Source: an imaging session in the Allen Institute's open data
# Less than a millimetre of spout travel changes which motor cortex cells fire most

A mouse earned water by raising the activity of one neuron in its motor cortex. That neuron pulled a drinking spout towards the mouth in small steps. Sometimes it pulled one step further than necessary, leaving the spout about 0.7 mm closer than usual. The reward was the same, but the surrounding cortex treated the two outcomes very differently. Six neurons responded mainly when the mouse licked the nearer spout, and four mainly when it licked the farther one.

Influence also seems to have run the other way. Left alone, the controlling neuron fired in bouts lasting several seconds. Once sustained licking began, it fell almost completely silent. The session thus suggests a loop that passes through the outside world: one cell helps set where the spout stops, the spout's position shifts which neighbours fire most, and drinking ends the first cell's activity.

## The circuit and the experiment

Layer 2/3 of primary motor cortex contains interconnected excitatory neurons that combine sensory and motor signals and pass them to the deeper output layers. Here 23 of them were followed 125 µm below the surface in a 15-week-old, head-fixed male mouse. They expressed the calcium indicator GCaMP6s and were imaged about 19 times a second, without correction for background fluorescence or brain movement. Activity is given as ΔF/F, the fractional rise in fluorescence, so that 1 means a doubling. A "burst" or "event" is an abrupt calcium rise, probably reflecting several spikes. The experimenter chose the cells, so their proportions do not describe the whole layer.

Five minutes of rest preceded 103 trials spread over 28.5 minutes. Each trial began with the spout withdrawing and a tone. Whenever one cell, the conditioned neuron, exceeded a brightness threshold, the spout advanced in steps of 0.68 mm. Nine steps within ten seconds made water available to the next lick, which also halted the spout. This happened on 71 trials. A new trial could start only after the neuron had stayed below threshold for half a second. The rig's threshold signal followed this neuron's fluorescence within about 0.05 to 0.2 s throughout, confirming the cell's identity and the timing.

In published work with this task, mice improve within tens of trials, and the conditioned neuron gains more activity than most of its neighbours (Daie and colleagues, 2026, bioRxiv preprint). This session had one addition. A period of blue light, 1 to 6 s long and logged as photostimulation, was programmed after every trial. The mouse had been injected with an unidentified virus three weeks earlier, so the light may have acted on neurons. The records do not give its target, nor how much training the mouse had already had.

## Fifteen quiet cells wake when the mouse licks

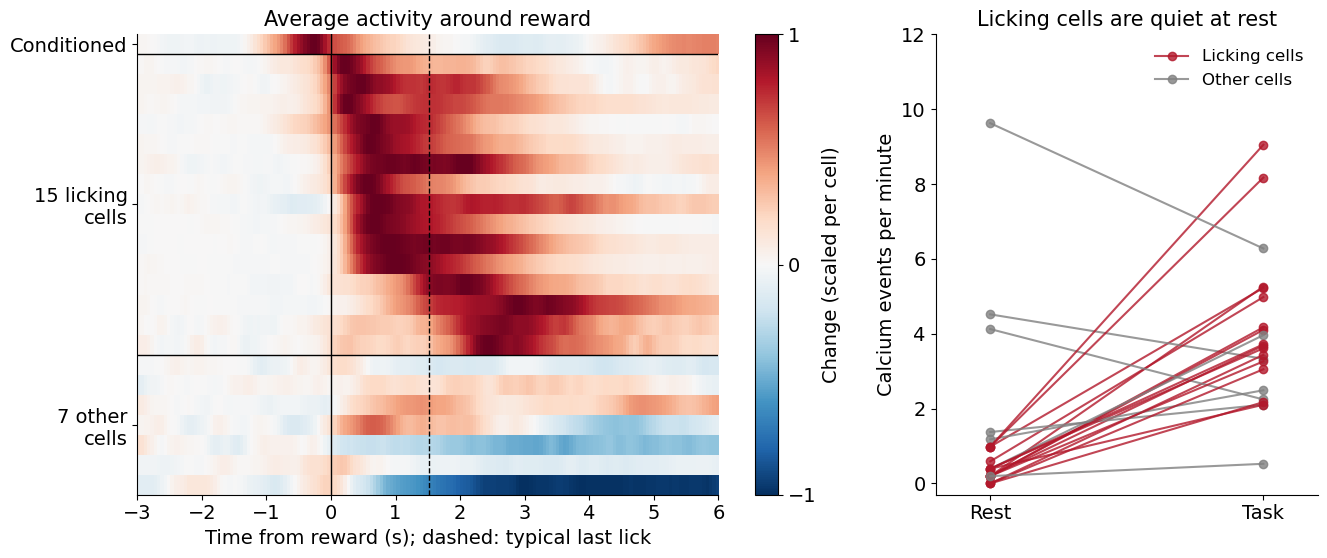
Fifteen of the 22 neighbours became more active after reward, each well beyond what randomly shifted reward times produced. These cells had been nearly silent at rest, with a median of 0.2 events per minute and none above about one. During the task their median was 3.7 per minute. The resting recording would have given almost no hint of what they do.

Activity was otherwise sparse. At a typical moment of rest, or of waiting within a trial, only one of the 23 cells was above 0.5 ΔF/F. During drinking, eight were. A typical cell's events rose by about 1.0 ΔF/F and its largest by about 3.5, with the biggest tenth supplying a fifth of the summed amplitude. Strong responders stayed strong: the ranking of the fifteen cells was similar in the first and second halves of the rewards (rank correlation 0.85).

The cells came in two waves. Eleven reached half their peak between 0.1 s before and 0.3 s after the rewarded lick. Four got there only after 1.2 to 1.9 s, around the time licking stopped (median 1.5 s). The two latest typically fired roughly half a second after the last lick, and later when licking lasted longer, although the link was loose (correlations of 0.36 and 0.38). They may accompany whatever ends a drink, such as swallowing or a change of posture.

Most of this activity did not need a fresh reward. The mouse made 19 bouts of three or more licks that delivered no new water, though many may have met leftover drops, and 13 of the 15 cells responded to them. For the median cell, the early response was as large as with water (ratio 1.04). One late cell showed no early response to these bouts, and another cell gave only a third of its usual one, so water may matter to a few. The likely source of the main response is the act of licking, through motor commands, touch from the mouth, or both.

## The spout's distance shifts the balance between two groups of cells

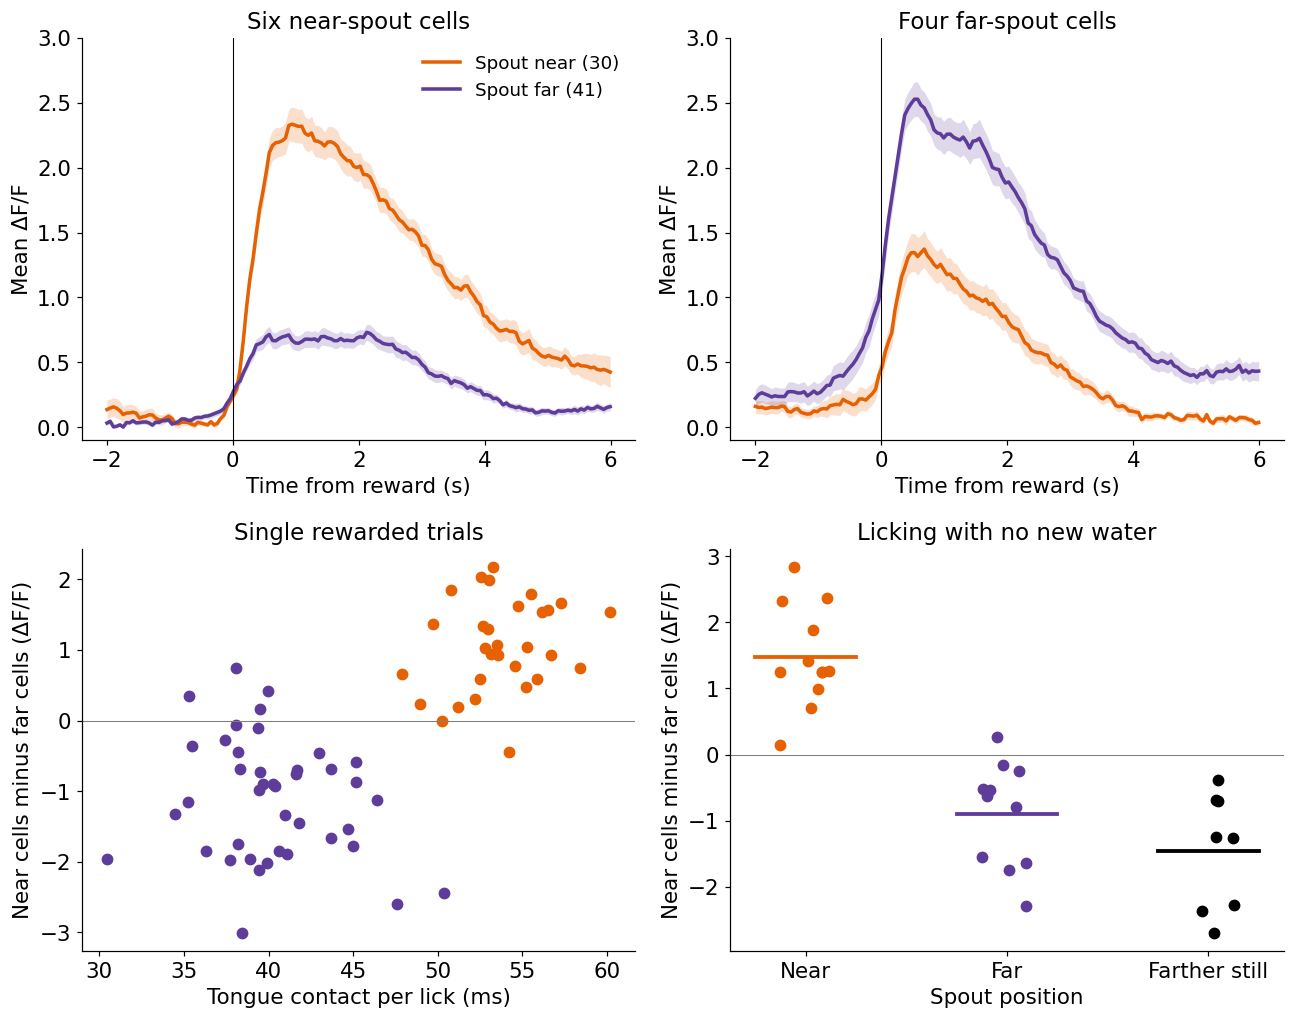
On 41 rewarded trials the mouse's lick stopped the spout after the minimum nine steps. On the other 30 it ran on before the lick and finished 0.7 to 0.8 mm closer. The tongue registered the difference. During drinking, each lick touched the near spout for a median of 53 ms and the far spout for 40 ms, with almost no overlap between trials. Licking also continued longer after the reward at the near spout, 2.0 s against 1.3 s.

Ten of the fifteen licking cells distinguished the positions (each p < 0.005). Six responded 1.7 to 4.8 times more strongly to the near spout, averaging 1.84 ΔF/F against 0.62. Four preferred the far spout by a similar range of factors, averaging 1.73 against 0.78. All ten kept their preference in both halves of the session. The fifteen cells together identified the spout's position on 68 of 71 held-out trials, where always guessing "far" would score 41.

The far group had a head start. In the second before the reward it already averaged 0.54 ΔF/F on far trials against 0.21 on near ones, probably because the mouse was reaching for a spout still on its way. Licking had begun before the reward on 21 of the 41 far trials but only 5 of the 30 near ones. Early licking does not account for the preferences, however. On the 45 trials without it, the near group still gave 1.83 at its preferred position against 0.56, and the far group 1.43 against 0.73.

The strongest evidence comes from licking without new water. Between trials the spout stayed where it had stopped, and during trials the mouse sometimes reached for it before it had arrived. There were 31 such bouts of at least two licks, none of which had been used to define the groups. The near group outweighed the far group in all 12 bouts at a near spout. The far group won in 18 of the 19 bouts at a far or still farther one. In licking of this kind each contact lasted about 70 ms at either distance, so the cells were not simply reporting how long the tongue touched.

One rival explanation is surprise, since an overshoot tends to follow a sudden rush of the spout. But among the 43 trials with a fast final approach, the near group still gave 1.78 ΔF/F at the near position and 0.55 at the far one, and the far group still did the reverse. Bout length cannot be the whole story either, because the position could be read from the first second of drinking on 69 of 71 trials. Brain movement differed slightly between the positions, yet 61 of 71 trials remained identifiable once its measured contribution was discounted. General arousal or shared background fluorescence would tend to move both groups in the same direction.

Neurons in the tongue and jaw region of mouse motor cortex are known to encode the direction of licking (Mayrhofer and colleagues, 2019, Neuron). The present cells suggest a similarly specific signal for reach. A plausible guess is that the far group accompanies a long, effortful protrusion and the near group a shorter lick. Without measured tongue and limb movements, command cannot be separated from touch, or from a bracing posture that goes with each kind of lick.

This matters for interpreting brain-computer interface experiments. Fast approaches, which the conditioned neuron's bursts drive, ended at the near position on 56% of trials, against 21% for slow approaches. Neighbours can therefore appear to track the conditioned neuron's performance when the connection actually runs through the apparatus and the tongue.

## The conditioned neuron's bouts end when sustained licking starts

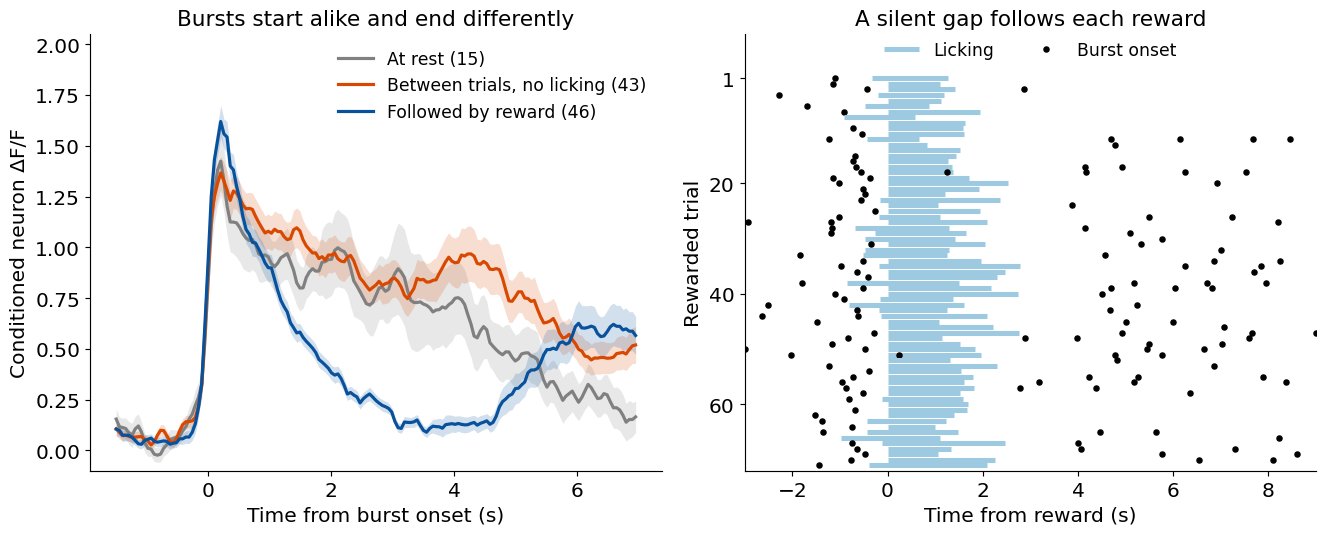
The conditioned neuron's bursts began in much the same way in three settings. Over their first 0.6 s, bursts arising from a quiet baseline averaged 1.19 ΔF/F at rest, 1.25 between trials and 1.38 when they led to reward. Their endings differed sharply.

At rest, and between trials when the mouse did not lick, a burst usually opened a longer bout. Two to 3.5 s after onset, activity still stood at 0.83 and 0.86 respectively. After a rewarded burst it had fallen to 0.23. A second burst followed within 3.5 s in 7 of 15 cases at rest and 24 of 43 between trials, but in only 2 of 46 rewarded cases. The rewarded signal decayed with a time constant of about 1.3 s, roughly what this slow indicator would do if spiking had simply stopped.

Across all 71 rewards, only two bursts began between 0.3 and 2.8 s afterwards, where the neuron's average rate predicts about 25. Bursting resumed at around four seconds. New water was not required: the same window after the 19 unrewarded bouts of three or more licks held no bursts, against about seven expected. One or two isolated licks were not enough, and 21 such episodes were followed by seven bursts, just what the average rate predicts. The silence after reward began some two seconds before the blue light, and while most neighbours were at their brightest, so neither the light nor a general dimming explains it.

Local inhibition is one candidate mechanism. In a nearby frontal licking area, fast-spiking inhibitory neurons fire earlier and longer than excitatory neurons during licking, and about 15% of responsive excitatory neurons are suppressed (Giordano and colleagues, 2023, Journal of Neuroscience). The licking cells here could recruit such inhibition. Alternatively, the conditioned neuron may accompany some other movement that the mouse abandons in order to drink.

One observation calls for caution. Seventeen bursts within trials were also brief although no licking followed. They were only half the usual size, as larger ones would have brought the spout in, but being in a trial may itself shorten bursts.

## Improvement may largely have been a return to resting activity

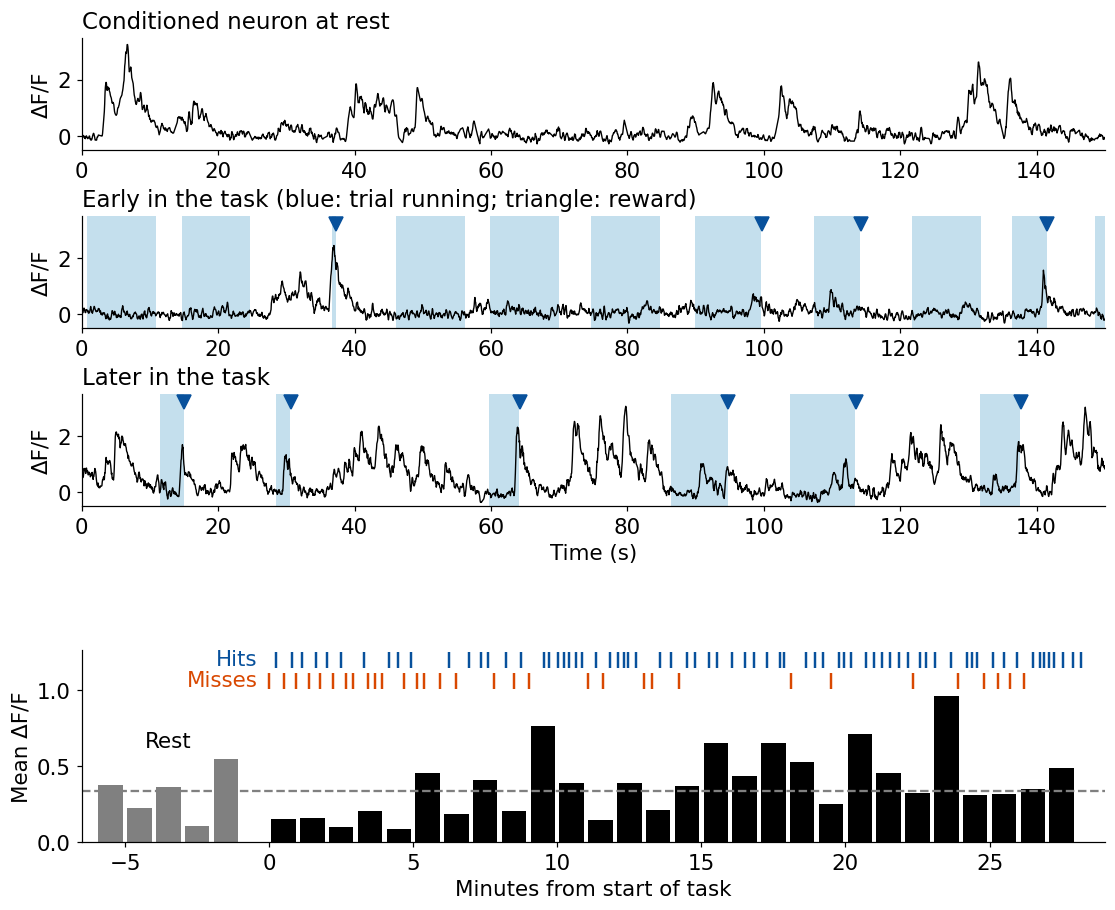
The mouse succeeded on 10 of the first 25 trials and 61 of the remaining 78, a rise from 40% to 78% across a dividing point chosen by eye. The experimenter changed the threshold on some of the later trials, but success was also 78% on those with the original setting. The conditioned neuron's mean activity rose from 0.19 to 0.43 ΔF/F, and its burst rate from 3.7 to 9.7 per minute.

The gain was fairly selective. Outside licking periods this neuron gained about 0.3 ΔF/F, the most of any cell, while the typical neighbour gained about 0.03. Drift is an unlikely cause, because baseline brightness fell by about a tenth across the cells, which would make a fixed threshold harder to reach.

So far this matches the standard account of rapid learning. The rest period complicates it. Before any reward was on offer, the neuron already averaged 0.34 ΔF/F and burst 6.5 times a minute. Its early task activity lay below that level and its later activity somewhat above. Passed through an approximate simulation of the task, the resting activity would have won 62 to 70% of trials. The same simulation gave 32 to 43% for early task activity and 68 to 74% for later activity.

Much of the improvement could therefore be recovery from a dip at the start of the task, perhaps as the mouse settled into a state in which this cell normally fires. The evidence is suggestive only. Five minutes of rest is a short sample for so episodic a cell, and its mean activity differed reliably from neither the early task (p = 0.09) nor the later task (p = 0.34). If the cell was picked for being lively during that rest, the dip would be exaggerated. Reinforcement could also be what brought the activity back.

## The neuron fired more, but its timing did not improve

The tone never came to trigger the conditioned neuron. Its activity in the two seconds after the tone was 0.16, 0.21, 0.15 and 0.18 ΔF/F in successive quarters of the trials. The first quarter of the successes took a median of 5.4 s and the last quarter 5.0 s. On 19 of the 71 successes no clear burst immediately preceded the reward, and the spout crept in on smaller fluctuations, some of which were probably measurement noise.

Most of the cell's output earned nothing. Of its 238 bursts, 157 began between trials. Its mean activity there was 3.8 times that within trials, and the two roughly doubled together as the session went on. Because the next trial had to wait for quiet, the neuron held up the task for a total of 320 s, nearly a fifth of the session, and once for 26 s.

It would be tempting to conclude that the cell preferred the gaps between trials, but the rules can create most of this pattern. Trials start only when the cell is quiet and end soon after it fires, which pushes long bouts into the gaps. Even the resting activity gave a ratio of about three in the simulation. The data fit a general rise in the cell's readiness to burst, with little sign of a learned response to the cue.

Nor did the end of the blue light clearly release it. Twenty-one bursts began within 0.75 s of the light ending, against 16 expected with the light durations shuffled (p = 0.07), and 36 began during the light periods. Since every trial had light, a slower influence on learning cannot be tested.

## One neighbour stays active while the mouse waits for the spout

When the spout withdrew and the tone sounded, one cell rose by 0.52 ΔF/F on average, about twice as much as any other. This response was unchanged between the first 25 trials and the rest. The cell then kept producing events for as long as the trial ran, averaging 0.90 ΔF/F within trials against 0.21 between them. It fell quiet after reward, and also after a trial ran out unrewarded, dropping from 1.03 to 0.37 within a few seconds.

This cell and the conditioned neuron were both busy at rest, where they tended to take turns (correlation −0.22). Their correlation in the task was similar, −0.20 away from rewards, but mostly because one was active within trials and the other between them. Within either period it was only about −0.07. The cell's mean activity fell from 0.74 to 0.42 ΔF/F after the first 25 trials, partly because trials came to fill less of the time (38% against 54%). Its activity within trials did not fall reliably.

Its response at the start of a trial did not predict whether that trial would fail, which argues against its directly holding the conditioned neuron back. A simpler guess is that it accompanies a posture or state that the mouse adopts while waiting for the spout, and sometimes also at rest.

## What the session suggests

These upper-layer neurons seem to belong to different activities that seldom overlap. One cell is active while the mouse waits in a trial, another fires in long spontaneous bouts, and a large, normally quiet group takes over for licking. Within that group, a change in target distance of under a millimetre shifts the balance between two stable sets of cells.

The interface attached a reward to one of these existing patterns. The mouse may have succeeded mainly by spending more time in the state that produces it, with no need for a new, precisely timed command. That reading is a hypothesis from 23 selected cells in one animal. The tuning to spout position and the silence during sustained licking are the firmer results, because both appeared again when the mouse licked and no new water came.

